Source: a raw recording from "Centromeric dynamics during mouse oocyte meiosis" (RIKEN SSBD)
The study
Confocal time-lapses of mouse oocytes in meiosis, concerned with SUMO, PIAS ligases (SUMO E3 ligases), Sgo2 and PP2A at centromeres, and with centromeric cohesion.

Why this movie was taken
It is one of several recordings of oocytes expressing a dominant-negative PIAS tethered to kinetochores through CENP-C, with a Rec8 fragment as linker. Here the linker is, by its name, cleavable (mNeonGreen-PIAS(dn)-Rec8f-CENP-C); companion movies use a non-cleavable version, Rec8f(nc). Rec8 is a meiotic cohesin subunit that separase can cut. Left panel: green is mNeonGreen on the fusion, magenta is H2B-mCherry (chromosomes), as a maximum projection of 10 planes 2.6 µm apart. Right panel: transmitted light, middle plane only. 161 frames, about 5.86 min apart, 0 to 937.1 min; 0.119 µm per pixel, 30 µm field. The stage at the first frame is not recorded. Two frames are missing and black. Jumps of the whole field are probably microscope re-centring. Images are smoothed, gamma 0.8, with one fixed contrast per channel, so a weak channel may show mostly background; bleaching is uncorrected. Depth is lost in the projection.
Question the movie was meant to answer (inferred from the record): where is the tethered fusion seen over time, and how do the chromosomes behave in an oocyte expressing it?

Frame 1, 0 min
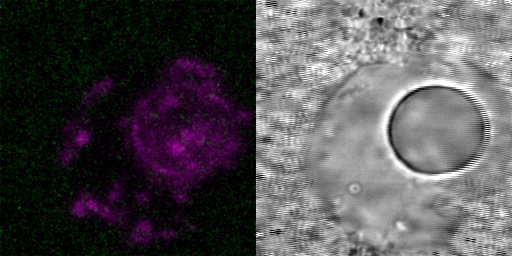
The oocyte is still in prophase I arrest, with its germinal vesicle intact: transmitted light shows a smooth nuclear boundary enclosing a single large nucleolus, roughly 11 µm across. H2B-mCherry marks chromatin wrapped around that nucleolus as a rim, with brighter patches over it and separate clumps toward the nuclear periphery. This resembles the surrounded-nucleolus state, which in other work accompanies transcriptional silencing and competence to mature. Individual bivalents cannot yet be resolved.

When arrest lifts, Cdk1 activity normally breaks down the envelope, chromosomes condense, and a spindle forms around them. Rec8 cohesin holds each bivalent together; at anaphase I separase cuts it along the arms, while Sgo2 and PP2A shield it at centromeres, so homologues part but sister chromatids stay joined until meiosis II.

Here CENP-C should carry a dominant-negative PIAS to kinetochores, probably interfering with local SUMOylation. The Rec8 fragment between them should let separase release the mNeonGreen-PIAS part, so loss of kinetochore signal could report cleavage, provided bleaching is excluded. For now, mNeonGreen shows only scattered background and no convincing centromeric foci; the fusion may be scarce, still being made, or too dim at this fixed contrast.

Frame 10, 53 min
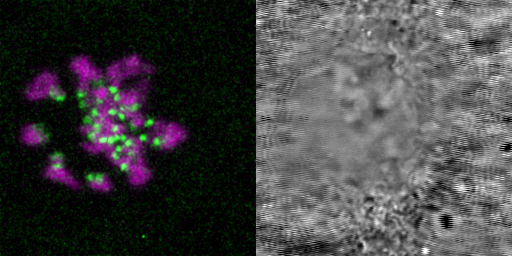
The oocyte has left prophase arrest. Between 12 and 35 min the germinal vesicle breaks down: its smooth boundary and the large nucleolus both disappear, as expected when rising Cdk1 activity disassembles the envelope and nucleolus. The chromatin freed from the nucleolar surface then condenses, and the loose H2B-mCherry strands of 35 min shorten into compact, partly separate chromosome bodies by 53 min.

The fusion now marks centromeres. Foci are clear by 35 min and brighten into dozens of discrete spots on chromatin, so CENP-C targeting works and the earlier absence was not failed targeting. Loss of the nuclear barrier may have let the fusion in, while continued synthesis and centromere compaction could add to the signal.

On outlying chromosomes the foci face the central mass and the arms point outward. Early microtubules probably draw kinetochores inward, though none are labelled. Retained mNeonGreen fits an uncut Rec8 linker, with separase presumably still inhibited.

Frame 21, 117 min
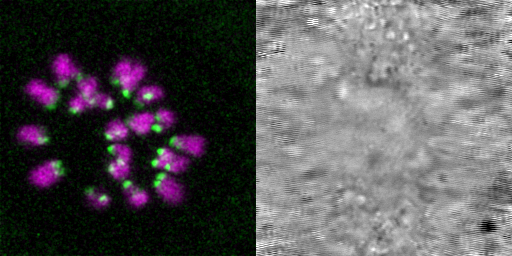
The oocyte is in prometaphase I, and its bivalents are individualizing and spreading apart. The crowded central mass opens between 64 and 94 min, and the arms shorten into compact, rounded bodies. By 117 min most bivalents stand alone, though some still overlap. They lie in an irregular ring around a space where the projection shows no chromatin. In other mouse oocytes, chromosomes move outward over a growing ball of microtubules and gather in a prometaphase belt. The same is probably happening here, with the unlabelled microtubules filling that space.

On many peripheral bivalents the fusion's foci still cluster at the inward end, arms outward, supporting the earlier inference of inward pull. Because both centromeres often share one side, few bivalents look stretched between opposite poles. Biorientation has probably barely begun.

Kinetochores keep their mNeonGreen, and no homologues are seen separating, consistent with uncut Rec8 on both linker and arms. So far, the dominant-negative PIAS has not visibly prevented condensation or individualization.

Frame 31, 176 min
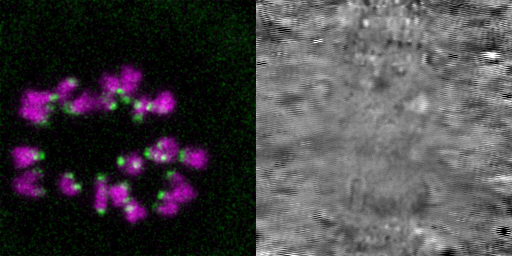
The oocyte remains in prometaphase I, with its bivalents rearranging around what is probably a growing, still unlabelled microtubule mass. Bivalents that crowded the inner side of the ring shift outward, mostly after 146 min, and the chromatin-free space widens into a corridor between two arcs. This is not anaphase: many foci still face the corridor with arms trailing outward, whereas segregating homologues would lead with their centromeres away from it.

A few bivalents now look stretched. By 176 min one is a narrow rod with fusion foci at its two ends, as if homologous kinetochores were pulled in opposite directions while arm cohesin resists. That suggests biorientation is starting on individual bivalents, though the projection could mimic it, and many others still carry both centromeres on one side. No metaphase plate has formed.

The mNeonGreen foci persist without abrupt loss, so the linker shows no sign of separase cleavage; small brightness changes could reflect depth or bleaching.

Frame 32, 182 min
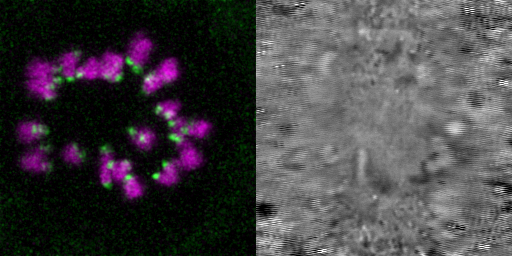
The oocyte is still in prometaphase I. Most of the displacement over these 6 min is shared by all the bivalents, so it is oocyte drift or re-centring rather than chromosome movement. Relative to its neighbours, one bivalent moved about 2 µm toward the opposite arc, so the corridor's open end now looks nearly closed and the bivalents form a rounder ring. This is better read as a prometaphase belt being reshuffled than as two arcs moving apart. Kinetochores or arms probably slid along the surface of the unlabelled microtubule mass, though rotation in the projection could contribute.

The rod-shaped bivalent keeps fusion foci at both ends and a similar length of about 4 µm, which modestly supports opposing pulls held by intact arm cohesion. Many neighbours still turn their foci inward, so biorientation remains incomplete.

Foci have dimmed on a few bivalents but stay bright on others. This patchiness fits changes in depth better than separase activation, which should release mNeonGreen from all kinetochores.

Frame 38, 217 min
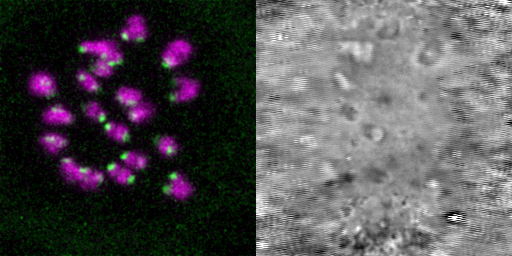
The oocyte is still in prometaphase I, but biorientation is spreading to more bivalents as some move from the belt's rim into its interior. A small bivalent on the inner side of the ring had its centromere foci mostly on one side through 187 min. By 193 min it is a rod with fusion foci at both ends, as expected if its second homologous kinetochore had captured microtubules from the opposite side, though turning in the projection could contribute. By 205 min at least three such rods, each roughly 3 µm long, share nearly the same tilt, suggesting that the unlabelled spindle is acquiring a common axis. One of them is probably the rod already stretched at 182 min: it overlapped its neighbours at 187 min, then emerged with foci still at both ends, so its opposing pulls look lasting.

Bivalents now occupy the formerly empty interior, probably moving inward or across the spindle surface, although tilting of the belt could also produce this. They form no plate, and several outer bivalents still have both foci facing inward. Fusion foci persist and paired homologues remain joined, so nothing indicates separase cleavage.

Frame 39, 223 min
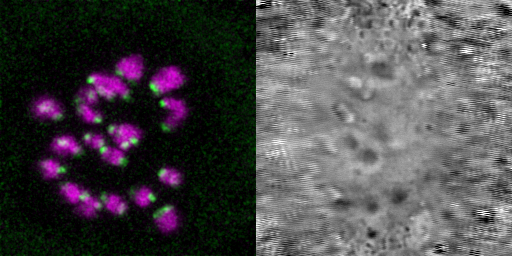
The oocyte is still in prometaphase I, and its bivalents are still sorting individually rather than congressing onto a plate. About 3 µm of the displacement is shared by the whole group, so it is drift or re-centring. Within that, many outer bivalents sit roughly 1 µm closer to the centre, although spindle tilt could mimic this.

Two interior rods keep fusion foci at opposite ends with a similar tilt, supporting biorientation along a common axis. On one outer bivalent, the two foci spread from about 2 to 3 µm apart while the arms bow outward. Its homologous kinetochores are probably being pulled apart along the spindle surface while arm cohesion and chiasmata hold, though rotation could contribute.

Two neighbouring bivalents separate, one returning toward the ring, so movement into the interior is reversible. Several outer bivalents still face inward. The persisting foci give no sign of separase cleavage.

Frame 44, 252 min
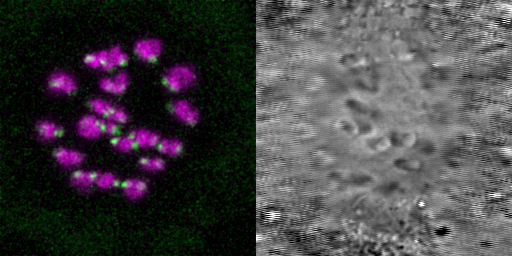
The oocyte remains in prometaphase I, with more bivalents turning onto a shared axis but still not congressing. The interior cluster opens between 234 and 246 min into chains of rods lying nearly end to end. Many have fusion foci toward opposite ends and a similar tilt, as do a small rod beside the longest chain and some bivalents in the outer row. This strengthens the case for a spindle axis along that tilt. A metaphase plate would instead set bivalents side by side across the axis, so these are probably still spread along the unlabelled spindle.

The bowed outer bivalent gives the best evidence of tension: its foci spread from about 3 to nearly 5 µm by 234 min, then return to 3–3.5 µm by 240 min with the homologues still joined. Intact arm cohesion probably resisted a transient pull, though rotation contributes. Other outer bivalents still face inward, and the persisting foci show no separase release.

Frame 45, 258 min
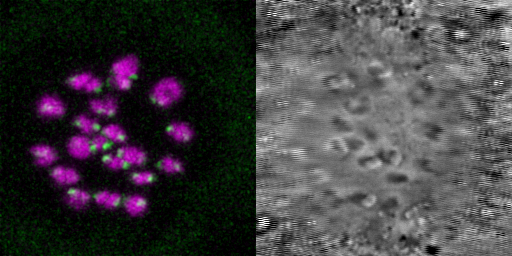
The oocyte remains in prometaphase I, and its end-to-end chains are breaking into individual bivalents. About 2 µm of the displacement is shared, so it is drift or re-centring. Beyond that, gaps of roughly 1 µm open within the upper interior chain, between the longest chain and its outermost rod, and in the outer row.

This is not homologue separation. The clearest separated rods keep fusion foci at both ends, about 2 µm apart, and some 20 bodies can be counted, allowing for one overlap, matching the mouse's 20 bivalents. The chains at 252 min were therefore probably temporary neighbours, each bivalent pulled independently along the unlabelled spindle. Most rods keep their common tilt after parting, supporting biorientation along that axis.

In the upper row, a bivalent freed from its neighbour has foci about 3 µm apart, probably under tension. Some outer bivalents still face inward and no plate has formed. Persisting mNeonGreen gives no sign of linker cleavage.

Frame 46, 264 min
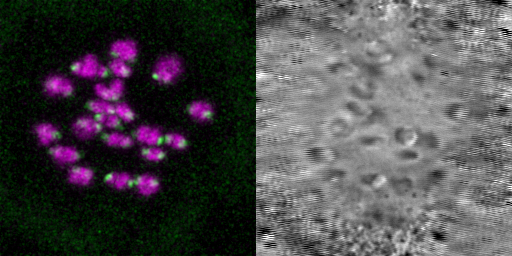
The oocyte is still in prometaphase I. Its bivalents are being repositioned independently along the spindle's probable axis, without congression. About 2.5 µm of movement is shared, so it is drift or re-centring. Beyond that, two overlapping interior bivalents slide apart, their centres going from about 2 to 3.6 µm, and one now sits end to end with a former outer neighbour. Such partner exchange supports the view that chains are temporary.

The outermost bivalent on that side moves about 1.7 µm farther out relative to the group. Its outward-facing focus is now brighter than the inner one, so its outer kinetochore may have captured microtubules, though rotation could produce this.

The stretched bivalent in the upper row widens slightly, from about 3.2 to 3.6 µm between foci, consistent with tension against intact cohesion. A V-shaped interior bivalent still holds both centromeres on its inward side, arms outward, so biorientation remains uneven. About 20 bodies are still countable and fusion foci persist, showing neither homologue separation nor linker cleavage.

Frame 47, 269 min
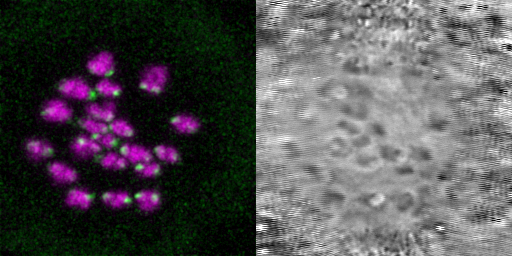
The oocyte is still in prometaphase I, its bivalents shifting without congressing. Just over 2 µm of movement is shared, so it is drift or re-centring. Beyond that, the uppermost bivalent slides nearly 2 µm sideways, away from its neighbour, and the opposite outer row levels into a line. Those shifts suggest a slight turn of the group, but most interior rods keep their tilt, so bivalents probably also slide individually along the unlabelled spindle.

The outermost bivalent returns about 1 µm toward the group, and its inner focus is now the brighter one. The outer-kinetochore capture I suggested at 264 min is therefore weakened, as rotation or depth could explain both brightness patterns.

The large outer bivalent now shows two foci on its inward side, arms outward, so it is clearly not bioriented in this view. An interior rod parts from its end-to-end neighbour, with its own foci about 3 µm apart, while the stretched upper bivalent holds near 3.7 µm. Twenty bodies and persisting foci argue against homologue separation or linker cleavage.

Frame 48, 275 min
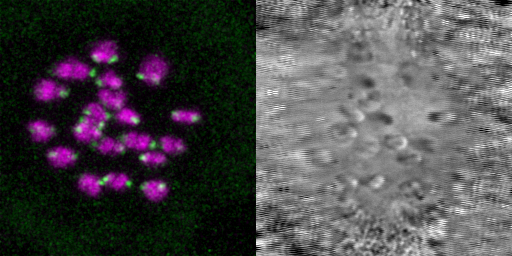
The oocyte is still in prometaphase I, but three interior bivalents now lie side by side, the first local hint of plate-like order. One slides about 1.5 µm relative to the group to bridge its two neighbours, and paired fusion foci face opposite ways across the stack, roughly 2.2–2.6 µm apart. Opposing microtubule pulls probably hold them across a shared axis, though depth overlap could imitate this; elsewhere there is no plate.

Several outer rods turn nearly parallel. A simple in-plane turn of the group does not explain this, because their direction of rotation opposes the slight turn in the positions of the outermost bivalents. Individual realignment is likely, with spindle tilt possible. One outer bivalent now has chromatin drawn out toward an inward focus, as if that kinetochore is being pulled. Two others approach until their facing foci nearly touch, probably another temporary neighbouring.

The large outer bivalent still faces inward. Fusion foci persist and about 20 bodies remain accountable, giving no sign of linker cleavage or homologue separation.

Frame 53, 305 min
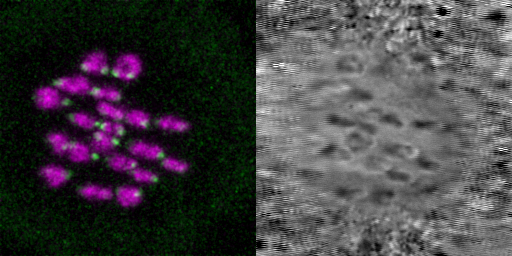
The oocyte is still in prometaphase I, and biorientation is spreading without stable congression. By 305 min most rods, inside and at the edge, share one tilt, and several clearly carry fusion foci at both ends. Opposing pulls are probably turning them onto a common spindle axis.

The plate-like hint at 275 min grew but did not last. By 293 min interior bivalents crowded into a column across that axis; by 305 min it had loosened and one rod had slid outward to lie end to end with an outer bivalent. Kinetochores are probably still exchanging or correcting attachments.

The two lower bivalents whose foci nearly touched have parted, from about 3.3 to 5 µm, confirming temporary neighbouring. The large outer bivalent, a ring in several views and perhaps joined by two chiasmata, moves about 2 µm closer to the uppermost bivalent with both foci still on its inward side.

Twenty bodies show no homologue separation. The foci persist on all of them but have slowly faded to about two thirds of their early-prometaphase contrast while H2B-mCherry held steady. With homologues still joined, bleaching or gradual exchange at kinetochores explains this better than separase.

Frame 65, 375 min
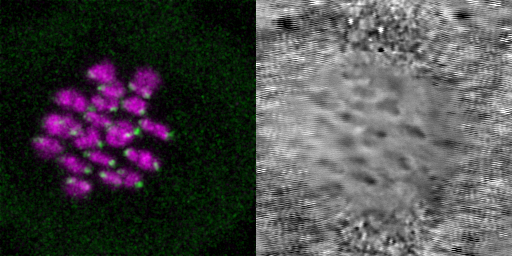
More than five hours after envelope breakdown, the oocyte's bivalents are still joined and draw closer together without forming a visible plate. The group narrows from about 18 to 16–17 µm in both directions, so this is a general tightening rather than collapse onto an equator seen edge-on. Transmitted light shows a round, granule-free zone roughly 20 µm wide around the bivalents, without clear fibres. This is probably the spindle, perhaps strongly inclined toward the viewer, in which case an aligned plate would also look like a spread group.

The interior bivalents crowd together from about 340 to 363 min, then partly loosen into nearly parallel rods with fusion foci at both ends. Rods and outer bivalents now turn in the same sense, the rods by roughly 10°, suggesting that the spindle itself is rotating. Lower bivalents again cluster and part, so their contacts remain temporary.

The large outer bivalent still holds both foci inward, showing that biorientation is uneven. In other mouse oocytes, chromosomes are aligned by about five hours after breakdown (PMC12457643). Two companion oocytes with this same fusion form an edge-on band within about that time, so the missing plate here is not an inevitable effect of the dominant-negative PIAS.

About 20 bodies give no sign of separase activity. The foci have nevertheless faded to about 60% of their early contrast while the diffuse mNeonGreen around the spindle has doubled. Companion oocytes with the non-cleavable linker fade similarly before anaphase, so this slow loss does not report cleavage.

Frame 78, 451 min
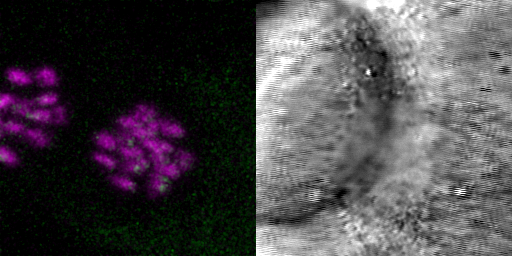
The oocyte has entered anaphase I and separated its homologues. Through 428 min bivalents are still joined and form no tight plate. By 439 min the group lengthens from about 16 to 20 µm along the rods' shared tilt and breaks into many more, smaller bodies, with one strand drawn out about 8 µm, either resisting homologues or aligned neighbours. Two groups are distinct by 445 min, and by 451 min they lie at least 13 µm apart along roughly that tilt, confirming it as the spindle axis. Separase has probably cut arm Rec8.

The fusion's foci had already faded to about half their early-prometaphase contrast. They halve again between 433 and 445 min, while H2B-mCherry falls by only about a quarter. So sudden a step argues against bleaching, and depth can explain only part of it. Linker cleavage probably contributes, but companion oocytes with the non-cleavable linker also lose about 30–50% of their foci contrast at anaphase, against about 55% here, so the loss alone does not prove it. Some faint foci remain.

A curved boundary now appears in transmitted light, probably a forming polar body, and one group is partly outside the field. No edge-on plate preceded segregation. Either the spindle swung into the image plane as anaphase began, or the oocyte divided with bivalents imperfectly aligned.

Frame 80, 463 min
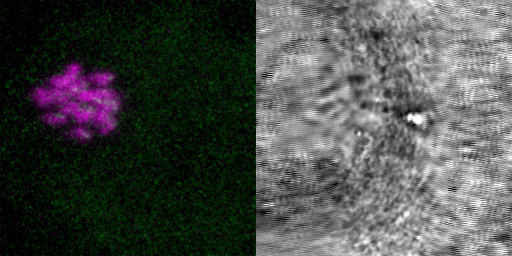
The oocyte is moving through late anaphase I, and its two homologue sets are now far apart. By 457 min the set already at the edge is gone from view. The field shifted by about 4 µm, which alone would have left part of that set visible, so the clear gap has probably grown from roughly 3 to at least 7–8 µm. Spindle elongation is the likely cause, although that set could also have left the imaged depth. Diffuse mNeonGreen background, probably cytoplasm, lies mostly on the other side, so the visible set is probably the one the oocyte keeps.

Those chromosomes stay together and tighten slightly, from about 11.5 to 10.5 µm across, their outlines merging as they gather, probably near a spindle pole. No chromatids scatter, which is compatible with protected centromeric cohesion, but overlap prevents counting.

The fusion's foci stay faint, at about 40% of their contrast just before anaphase, although H2B-mCherry regains its brightness by 463 min. Depth is therefore not the main reason, and cleavage of many linkers fits. The support is moderate: in this phase, companion oocytes with the non-cleavable linker keep about 50–70%, but so does one with the cleavable linker. Chromosome packing and other loss of the fusion must also contribute. Polar body extrusion cannot be confirmed here.

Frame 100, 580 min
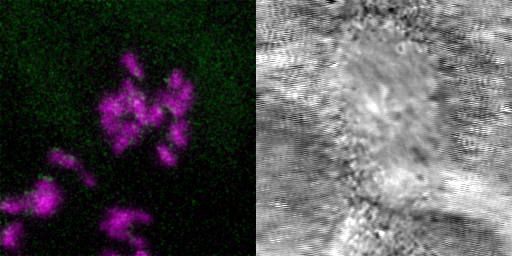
The oocyte has left meiosis I and is probably in prometaphase II. Its chromosome set packs into a rounded mass about 9 µm across at 480–504 min, loosens by 521 min and scatters by 539 min. No nucleolus or nuclear boundary is seen; mouse oocytes normally skip nuclear re-formation here, and renewed Cdk1 activity probably drives the dispersal.

Small bodies that stray from the set at 539–556 min are drawn back by 562 min. The set then lies in two short rows with fusion foci mostly between them and arms outward, fitting dyads held at their centromeres on a plate. By 580 min that order is lost and single bodies lie apart. The earlier recapture favours unstable attachment, but weak centromeric cohesion could also explain this, and overlap prevents telling dyads from single chromatids. A granule-free zone around them is probably the new spindle.

A curved boundary and separate chromosome clumps beyond the diffuse mNeonGreen of the oocyte cytoplasm now support polar body extrusion.

Foci brighten at 556–562 min to about 60% of their contrast just before anaphase, then settle near half. H2B-mCherry dims and recovers over the same period and the chromosomes unpack, so depth and packing explain part of this apparent return. Uncut or newly made fusion, bound once separase is inhibited again, could supply the rest.

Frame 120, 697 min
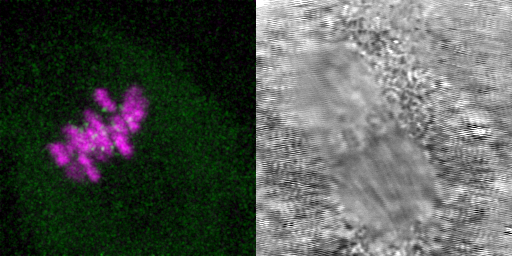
The oocyte has built a bipolar meiosis II spindle and is gathering its chromosomes at the equator, in late prometaphase or early metaphase II. They are still scattered at 597 min, regroup into an arc by 621 min, then form a loose band. By 697 min the band is about 12 µm long, with many rods parallel across it. Transmitted light now shows fibres running at right angles to the band, with granule-free zones on both sides. This strongly supports the spindle proposed at 580 min.

Several foci lie near the band's middle, as expected for dyads pulled toward opposite poles while centromeric cohesion holds. This regrouping argues against wholesale cohesion loss as the cause of the earlier scatter; unstable attachments explain it better. Outlying bodies, one with its focus facing the band, could be unaligned dyads or single chromatids.

The fusion persists as weak, sparse foci, probably while separase is inhibited again. Polar-body chromosomes leave the field by 656 min, so their fate is unknown.

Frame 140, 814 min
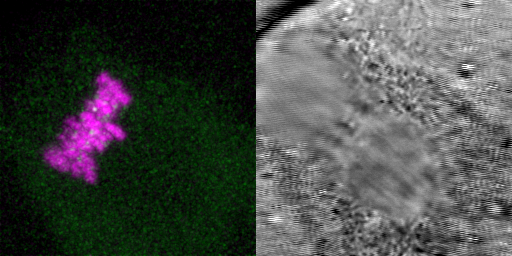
The oocyte has most likely reached metaphase II and is holding there. The equatorial band tightens only modestly along the spindle, its dense core going from about 4.7 to 4 µm thick, and it still widens at times and splays at its ends. The isolated body beside the band at 697 min can no longer be picked out by 756 min, and one projecting from the end at 738 min is largely drawn back by then. Opposing kinetochore pulls are probably restoring alignment, which argues further against widespread loss of centromeric cohesion, although sister pairs cannot be resolved.

Between 697 and 814 min the plate and the spindle fibres both turn about 15–20° the same way, with swings back and forth, and stay nearly perpendicular, so the whole spindle rotates or the oocyte rolls. A curved boundary appears beyond one pole, probably the oocyte surface.

No anaphase follows for about two hours, fitting the arrest that mouse eggs normally maintain through Emi2 inhibition of APC/C. Weak fusion foci persist mainly within the plate, consistent with inhibited separase and some uncut linker.

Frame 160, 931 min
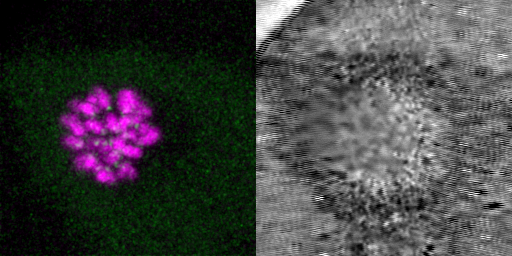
The oocyte is probably still holding at metaphase II, with its spindle turning to point along the line of sight. The plate stays edge-on until about 860 min, then broadens, mostly after 885 min, and by 931 min is a nearly round disc about 11.5 µm across, close to the earlier plate length of about 12 µm. Over the same period the long fibrous spindle in transmitted light shortens to a rounded, speckled zone, as expected for fibres seen nearly end-on. Dispersal of the plate would not explain this shortening. The oocyte may be rolling, or the spindle reorienting.

In this view, H2B-mCherry resolves many separate bodies, several pointing outward around the rim, with weak fusion foci mainly in the interior. That fits dyads on an intact plate, but sister kinetochores would overlap, so single chromatids cannot be excluded.

No anaphase occurs, and persistent foci fit inhibited separase. The scatter at 580 min may likewise have been partly tilt, weakening it further as evidence of cohesion loss.

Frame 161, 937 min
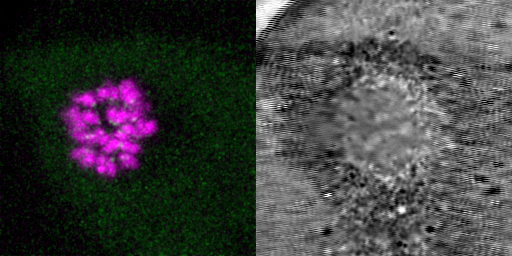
The oocyte ends the recording apparently still holding at metaphase II, its plate seen nearly face-on. Most of the roughly 1 µm movement is shared by the chromosomes and the granule-free spindle zone, so it is drift. Beyond that, chromosomes shift within the disc: a notch at the rim closes, while two small interior gaps join into a chromatin-free space about 3.5 µm long and 1.4 µm wide. Several faint fusion foci border it. Spindle microtubules probably pass through this space as kinetochores jostle around them, though a slight tilt could also open it in projection.

The disc keeps its width of about 11–12 µm, and no set moves away, so there is no sign of anaphase II. Across the movie, the fusion's foci lost about half their contrast slowly before anaphase I, halved again as homologues parted, and ended at about half their level just before anaphase. Cleavage of many linkers fits the anaphase step. The weak late signal by itself does not show it, because companion oocytes with the non-cleavable linker end at similar fractions. Whether the dominant-negative PIAS weakened centromeric cohesion remains open, because sister chromatids are not resolved.

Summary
The oocyte began in prophase I arrest (0 min), with chromatin around the nucleolus. Germinal vesicle breakdown came between 12 and 35 min. Chromosomes then condensed, and fusion foci marked centromeres from 35 min. By 117 min bivalents formed a belt, probably around a growing, unlabelled microtubule mass. Until about 428 min they turned onto a shared axis one by one, with changing neighbours and no edge-on plate. About 20 joined bodies remained countable through much of this, as expected if Rec8 cohesin still held homologues together. Meanwhile the foci slowly lost about half their contrast.

Homologues parted between 439 and 451 min, about seven hours after breakdown, and the foci halved again within about ten minutes. Separase probably cut arm Rec8 and at least some of the linker. The retained set dispersed around 539–580 min, then regrouped on a meiosis II spindle by 697 min. It apparently held at metaphase II from about 814 to 937 min, first edge-on, then nearly face-on, with weak foci and no anaphase II.

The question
The movie answers this partly. The fusion lies at centromeres through meiosis I, is strongest at 70–100 min, falls sharply as homologues separate (439–445 min), and stays as weak foci in meiosis II. The anaphase step fits linker cleavage, but the brightness evidence is modest. In three companion oocytes with the non-cleavable linker, foci also fade before anaphase, drop by 30–50% as it begins, and end meiosis II at a similar fraction. Bleaching, exchange, chromosome packing and depth therefore account for much of the decline.

Chromosomes condense, biorient unevenly, segregate, and later realign. This oocyte therefore completes homologue separation despite the fusion. Whether dominant-negative PIAS slows alignment or weakens centromeric cohesion is unanswered: there is no fusion-free control, and sister chromatids are not resolved. Companions do not settle it: one with the cleavable linker leaves several chromosomes off its meiosis II plate, while two with the non-cleavable linker keep most chromosomes together.

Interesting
1. The oocyte entered anaphase I without a visible edge-on plate, whereas two companions with the same fusion formed one. It may tolerate unaligned bivalents, or its spindle was inclined toward the viewer, as the round clear zone and short rods suggest. Confidence is moderate for the observation and low for the cause. Three-dimensional tracking with labelled microtubules and Mad2, against fusion-free controls, would test this.

2. Kinetochore foci faded by about half before any segregation, while diffuse mNeonGreen doubled and H2B-mCherry held steady. The same fading before anaphase, whether the linker can be cut or not, points away from separase and toward exchange, lost binding or bleaching. Confidence is high for the fading and low for its cause. Photobleaching recovery at single kinetochores, with reduced illumination as a control, would separate these.

3. One bivalent's foci spread from about 3 to nearly 5 µm, then drew back (223–240 min). Homologous kinetochores may have been pulled, then released during attachment correction. Confidence is moderate because rotation contributes. Fast three-dimensional imaging with Aurora kinase inhibition, scoring cold-stable fibres, would test it.

